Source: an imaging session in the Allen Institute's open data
# A motor cortex neuron goes quiet when it is needed, and its surroundings help earn the water

One neuron in the motor cortex of a mouse was given control of a water spout. At rest it had been the most active of the cells being watched. When the task began it went almost silent, and apart from two outbursts it stayed that way for about twenty minutes of trials. The mouse earned water anyway: after an early winning run its success slumped to 40%, then recovered to 94%. Much of the light that moved the spout seems to have come from an overlapping neighbour and from the surrounding tissue. When the chosen neuron finally came back, it fired in bouts lasting half a minute or more, which held up the next trial and cancelled the gain in speed.

The experimenter's note reads "looks like massive learning", with a warning that activity was extremely low at first. The cells suggest that two separate things happened: success recovered on a small rise in a faint, mixed signal, and later one neuron returned to a level of activity it had shown before.

## The circuit and the task

The cells lie 160 µm deep in primary motor cortex, in layer 2/3, in a four-month-old female mouse. Her excitatory neurons make the calcium indicator jGCaMP8s, which brightens when they fire. Layer 2/3 neurons combine sensory and other long-range input, excite one another, and drive the deeper cells that carry motor commands out of the cortex.

In this brain-computer interface task, the brightness of one "conditioned neuron" sets the speed of a motorised spout. Each trial starts with the spout withdrawing and a tone. If the neuron brings the spout 6 mm closer within 10 seconds, a lick releases water. The next trial cannot start until the neuron has dimmed below its threshold. Other work on this task found that mice improve within tens of trials, and that the conditioned neuron increases its activity more than the cells around it (Daie et al., 2026, bioRxiv preprint).

This session comprised three minutes of rest, two short false starts and a main run of 120 trials in 25 minutes. The mouse's earlier training is not documented. Twenty-one hand-picked cells gave usable signals. Activity is given as the percentage rise in brightness over a cell's floor, and "strong" means more than 60%, averaged over half a second. No record of the pupil, eyes or limbs was available, so statements about arousal and posture are guesses.

## The chosen neuron and a second cell traded places

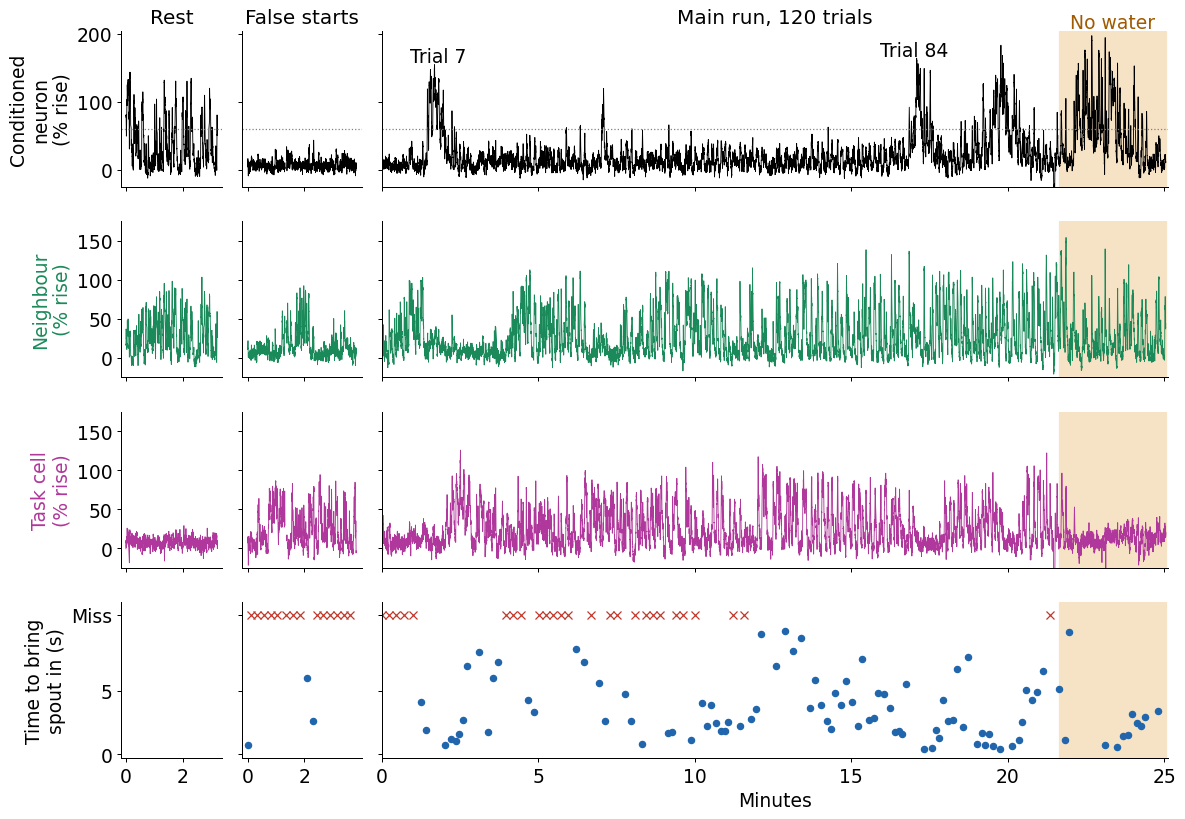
At rest, the conditioned neuron was strongly active 26% of the time (top row; the dotted line marks strong activity). Its neighbour reached 12%, and no other cell reached 2%. About a minute later the task began, and in nearly four minutes of false starts the conditioned neuron was never strongly active. Those 17 trials brought three rewards. The experimenter lowered the threshold in steps, and for much of the main run it sat only about 22% above the cell's floor.

A second cell, here called the task cell, did the reverse. It showed no strong activity at rest, then was strongly active for 11% of the false starts and 14% of trials 8 to 108.

The whole field faded by about a fifth between rest and the main run, but the silence came first. By the first false start, the typical brightness of the conditioned neuron and of its neighbour had fallen by about 29%, while that of the other cells had fallen by 1%. The neuron also remained capable of firing: on trial 7 it rose by more than 150%, and it fired again for five seconds on trial 31.

The likeliest explanation is that the conditioned neuron and the task cell belong to different behavioural states or movements. Layer 2/3 neurons in motor cortex are known to depend on context, even for equivalent grasping actions (Omlor et al., 2019, Nature Communications). A cell that stands out at rest may be tied to something the mouse stops doing once water is on offer. Selection may also play a part, because three minutes of rest could have caught the neuron in one unusually long active spell.

## Borrowed light helped move the spout

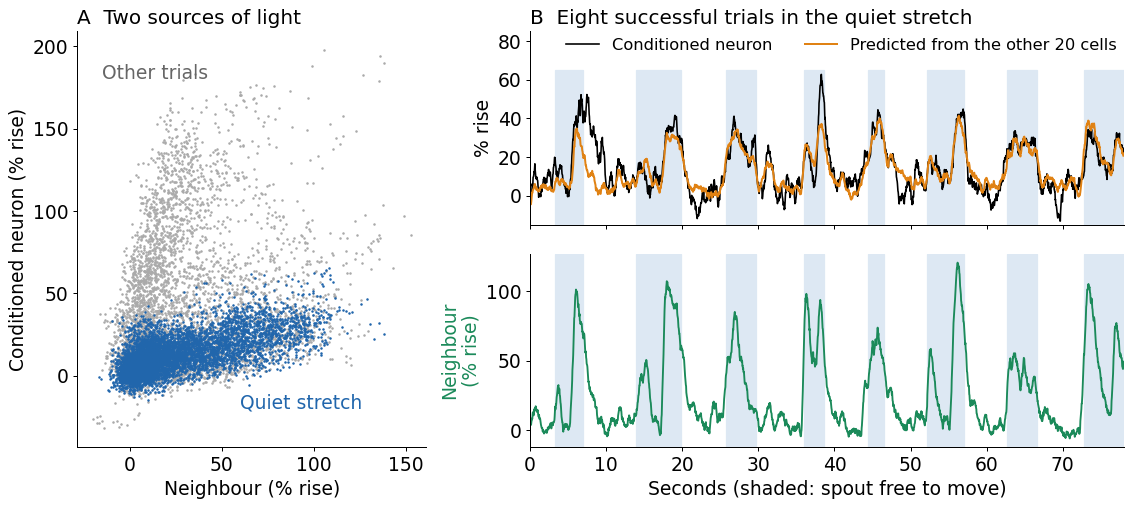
Trials 13 to 83, leaving out the outburst on trial 31 and the trial after it, form a quiet stretch of about 14 minutes. The conditioned neuron was strongly active for 0.2% of that time. Yet 49 of the 69 trials succeeded, and only four of those successes involved strong activity. The typical winning signal peaked at 42%, about a quarter of the height of the neuron's own bouts.

Part of that small signal belonged to the neighbour. The two cells shared frame-to-frame noise (correlation 0.11, against an average near zero for all pairs), as expected if their outlines cover some of the same tissue. They are nonetheless separate neurons. In panel A, the steep arm is the conditioned neuron firing with little response from the neighbour, and the shallow arm is the neighbour firing with a faint copy in the conditioned neuron.

During the quiet stretch, the neighbour alone predicted 38% of the variance in the control signal, on data not used to make the prediction. All 20 other cells together predicted 55% (panel B), against 24% from the timing of the trials alone. Roughly 10 to 20% of the neighbour's brightening appears to have leaked into the control signal. Because the threshold was so close, removing a leak of that size would have cut the drive to the spout by an estimated 40 to 64%.

The neighbour was not the only source. Trials 13 to 17 succeeded while it was silent, although slowly, in a median of 6.9 seconds. The other 19 cells predicted 45% of the variance without it. That could be light from the mesh of axons and dendrites around the cell bodies, or tissue movement. It could also be weak firing of the conditioned neuron in step with the rest, since the task cell, which clearly fired, was just as predictable. Either way, the low threshold let the mouse win with a signal that largely followed general local activity.

## Success recovered before the neuron returned

The main run opened with five misses and then 12 straight successes, helped by the outburst on trial 7. A slump followed: trials 18 to 47 brought 12 successes out of 30. Trials 48 to 83 then brought 34 out of 36. Rewards rose from 1.9 to 5.2 per minute with no easing of the threshold, a little above the 4.4 of the early run.

The average control signal was the same in the slump and the recovery, about 14%. While the spout was free to move, it averaged 15% in the first period and 22% in the second. But successful trials stop at a peak of activity, which flatters their averages, and among successes alone the two periods were alike, at 22% and 23%.

The fixed first second of each trial is a fairer test. There the control signal still rose, from 19% to 25%, but the task cell and the neighbour hardly changed, and the wider population stayed at 15%. On trials that followed a reward, the population's response was much the same in both periods.

Drift also matters so near a threshold. The conditioned neuron's floor crept up by about 2% between the two periods. The drive to the spout grew 2.4-fold, and would have grown 1.9-fold with a steady floor. The earlier fading of the field probably helped cause the slump in the first place.

The recovery therefore rested on a few percentage points of extra light in one cell's outline. Weak firing of the conditioned neuron could supply that, and so could stray light or a slight shift of the tissue, so it is not firm evidence of learning. My guess is that the mouse settled into a rhythm of effort during trials and quiet between them. That would require no knowledge of which neuron mattered.

## The neuron came back in bouts that overshot the task

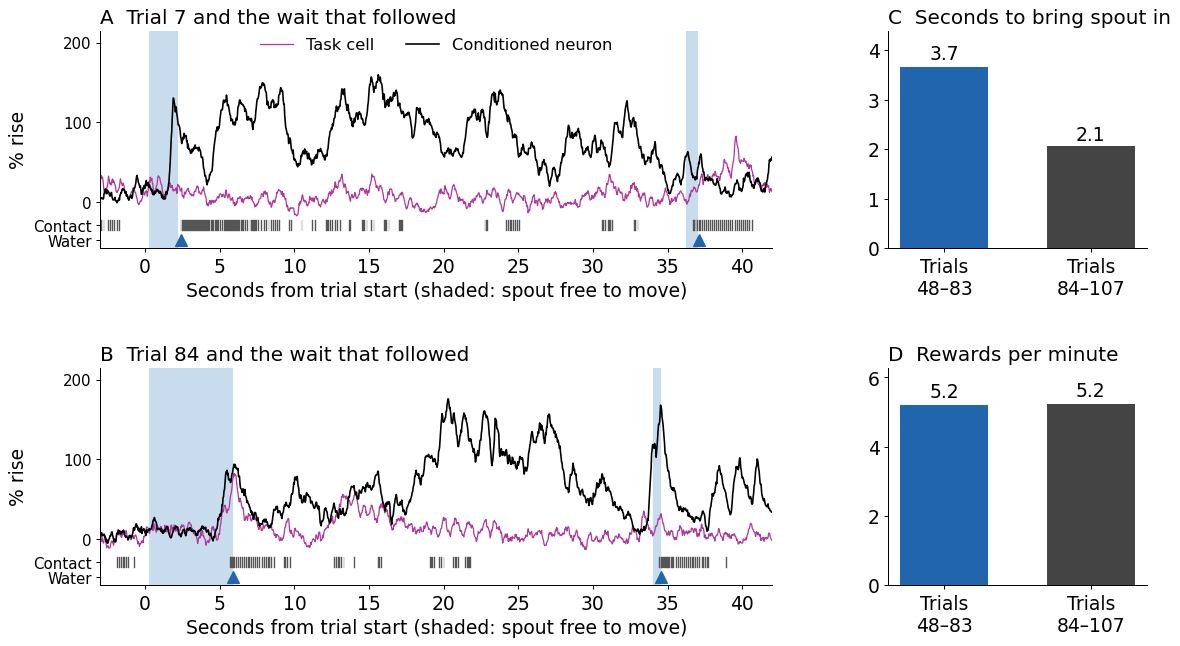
On trial 84 the conditioned neuron returned. It was strongly active for 24% of trials 84 to 107, close to its share at rest. The return came about three trials after the experimenter first made the spout harder to move, but the trials in between had been easy wins, so failure did not provoke it.

The firing was useful. Median travel time fell from 3.7 to 2.1 seconds, even though the experimenter kept making the spout harder to move. The speed came from trials 84 to 102, with a median of 1.6 seconds. On trials 103 to 107, when the same brightness moved the spout 3.6 times more slowly than at first, the bouts had subsided and travel took 4.9 seconds. Those trials were still won, helped by the cell now sitting about 8% brighter between trials. The small signal of trials 48 to 83 would have carried the spout only about 60% of the way in the time allowed.

But the spout needs less than a second of intense firing, and the neuron kept going. Counting across pauses of a few seconds, two bouts in this period lasted 47 and 35 seconds. The one on trial 7 had lasted 33, and one near the end of the session lasted 89. Of the neuron's 173 seconds of strong activity in the main run, only 9% fell while the spout could move, partly because firing itself ends that phase. Since a new trial had to wait for the neuron to dim, single waits reached 17 to 53 seconds. Waiting took up 60 of the 275 seconds spanned by trials 84 to 107, and the reward rate stayed at 5.2 per minute. Daie and colleagues saw the same trade-off in mild form: the gap between trials lengthened by about one second on average, but reward rates still rose.

The bouts were too long to be the indicator's afterglow, and they contained repeated fresh rises. The rig's estimate of focal depth barely changed during them. The task cell was never strongly active in the 122 seconds of the four longest waits, although it was rarely so (2% of the time) that late in any gap between trials. The two cells did sometimes fire together early in a bout, so their opposition is slow, and it is not evidence that one inhibits the other.

The spout offers a clue to what the mouse was doing. An ordinary lick touched it for 0.07 seconds. Only 14 of 2,660 contacts lasted more than a quarter of a second, and nine of those came during strong activity in the conditioned neuron, which accompanied just 9% of all contacts. On trial 7 one contact lasted 1.9 seconds. My guess is that the neuron fires during a sustained action near the mouth, such as grooming or pawing at the spout. Those few contacts cluster in a handful of episodes, and the neuron once fired on and off for 50 seconds with no contact at all, so only video could confirm the idea.

## The population switched on at the start and off at arrival, with or without water

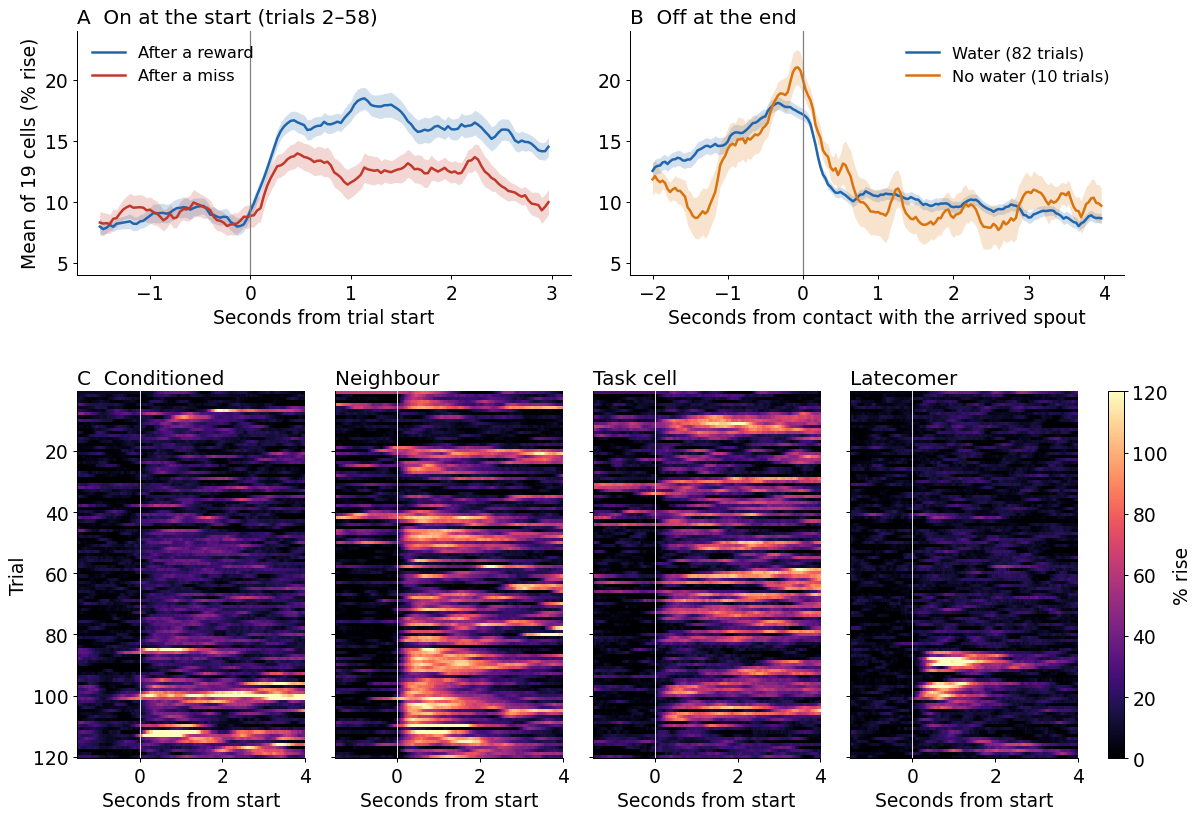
Sixteen of the 21 cells brightened at the start of a trial, and two dimmed. The average of the 19 cells other than the conditioned neuron and its neighbour rose from 8% to 15%. The neighbour was halfway to its peak 0.13 seconds after the spout began to withdraw, and the task cell after 0.20 seconds. The tone was logged at 0.18 seconds, so the sound or feel of the retreating spout is the likelier first trigger. The tongue typically did not reach the spout for another two seconds, but licks at a distant spout would go unrecorded.

Some of this response is shared background. With the signal common to the quietest cells discounted, seven cells kept a rise of about five percentage points or more. The brain also shifted by 1 to 2 µm in step with the trials, so the dimming may reflect tissue movement rather than inhibition.

When the mouse touched the arrived spout, 16 cells dimmed and four brightened slightly. The average fell from 17% to 10%, and half of that fall took only 0.23 seconds (panel B). Any peak tends to subside, but equally active moments without an arrival fell only to 13%. Bouts of licking before the spout had arrived also brought little decline, from 15% to 13%. Most of these cells were therefore quiet while the mouse drank at six to seven licks a second.

An apparent fault supplied a further test. On trials 109 to 119, contacts registered first on a second sensor whose valve was set to deliver nothing. The mouse brought the spout in and, according to the log, got no water. Recorded licks in the next three seconds dropped from a median of 19 to 3, though the fault makes that count less certain. The population still switched off, from 17% to 9%, and it fell on all ten dry trials with a prompt contact. Neither water nor sustained licking seems necessary. The activity probably accompanies the attempt to get the spout, and ends when the attempt does.

The two opposed cells parted again during the dry trials. The conditioned neuron began its 89-second bout on the third one, and was strongly active for 35% of this final period. The task cell showed no strong activity from the fourth onward. This fits the idea that the conditioned neuron's state is something other than focused work for water. It happened only once, however, and just after a brief disturbance that dimmed the whole field and shifted the image.

## The next start differed after rewards and misses

In trials 2 to 58, when outcomes were mixed, the population's starting response was seven percentage points after a reward and four after a miss (panel A; 32 and 25 trials, p about 0.02). Activity just before the start was the same in both cases. A reward may leave the mouse more alert. There is also a plain sensory explanation: after a success, the spout withdraws from right at the mouth and travels farther.

The neighbour went the other way. In the first second of a trial it averaged 60% after a miss but 27% after a reward (p about 0.04), and after a miss it was already more active before the start. Part of the contrast comes from one episode. After the first reward of the main run it showed no strong activity for more than two and a half minutes, through the run of 12 successes, and it resumed when misses returned. From trial 18 on, the gap was smaller and less certain (60% against 37%, p about 0.07). Early on, it may have been tied to something the mouse tries when failing.

That relation did not last. After rewarded trials, its level climbed from 11% in the opening trials to 29%, 46% and finally 79% in trials 84 to 108. Since its light helped move the spout, whatever drove it was being rewarded. Accidental reinforcement of the neighbour is a plausible explanation, although one session cannot separate that from the passage of time.

## Cells joined the trial response for a few minutes at a time

The most abrupt change belonged to a cell with no known link to the spout, the latecomer in panel C. For 85 trials its starting response averaged seven percentage points and never exceeded 24. It then exceeded 30 points on 15 of the 19 trials from 86 to 104, averaging 68 on those trials, and did so only once or twice afterwards. It appeared two trials after the conditioned neuron returned. Another cell had a similar spell on trials 22 to 27. In three of the 21 cells, responses came in runs more than chance or a steady trend would allow.

Starting responses grew over the session in nine cells and shrank in three. Between trials 18 to 47 and trials 84 to 107, the neighbour gained 48 points, the latecomer 39 and the conditioned neuron 20. By this measure the rewarded cell came third. Averaged over all the time in those periods, including the gaps where its bouts mostly fell, it came first, gaining more than 20 points against at most 7 for any other cell. Its change was thus selective in amount, as in the study by Daie and colleagues, but poorly timed to the task.

Responses that appear within a trial and vanish minutes later look more like changing input than lasting synaptic change. Movement signals are widespread in the mouse brain and especially strong in motor regions (Wang et al., 2025, Nature Neuroscience). My guess is that this mouse moved through several postures or actions, each recruiting its own few cells.

## What this session adds

In this one mouse, the recovery of success and the return of strong firing in the conditioned neuron were separate events, more than six minutes apart. The first rested on a small signal, much of it shared with other cells. The second restored about the share of strong activity that the neuron had shown at rest. It kept the mouse winning as the task got harder, but brought no extra water per minute. Nothing here measures synapses, and local plasticity may well have contributed. What the cells do show is two time scales in layer 2/3: a shared on-and-off pattern that follows each trial within a fraction of a second, and slower changes, lasting tens of seconds to minutes, in which neurons take part.

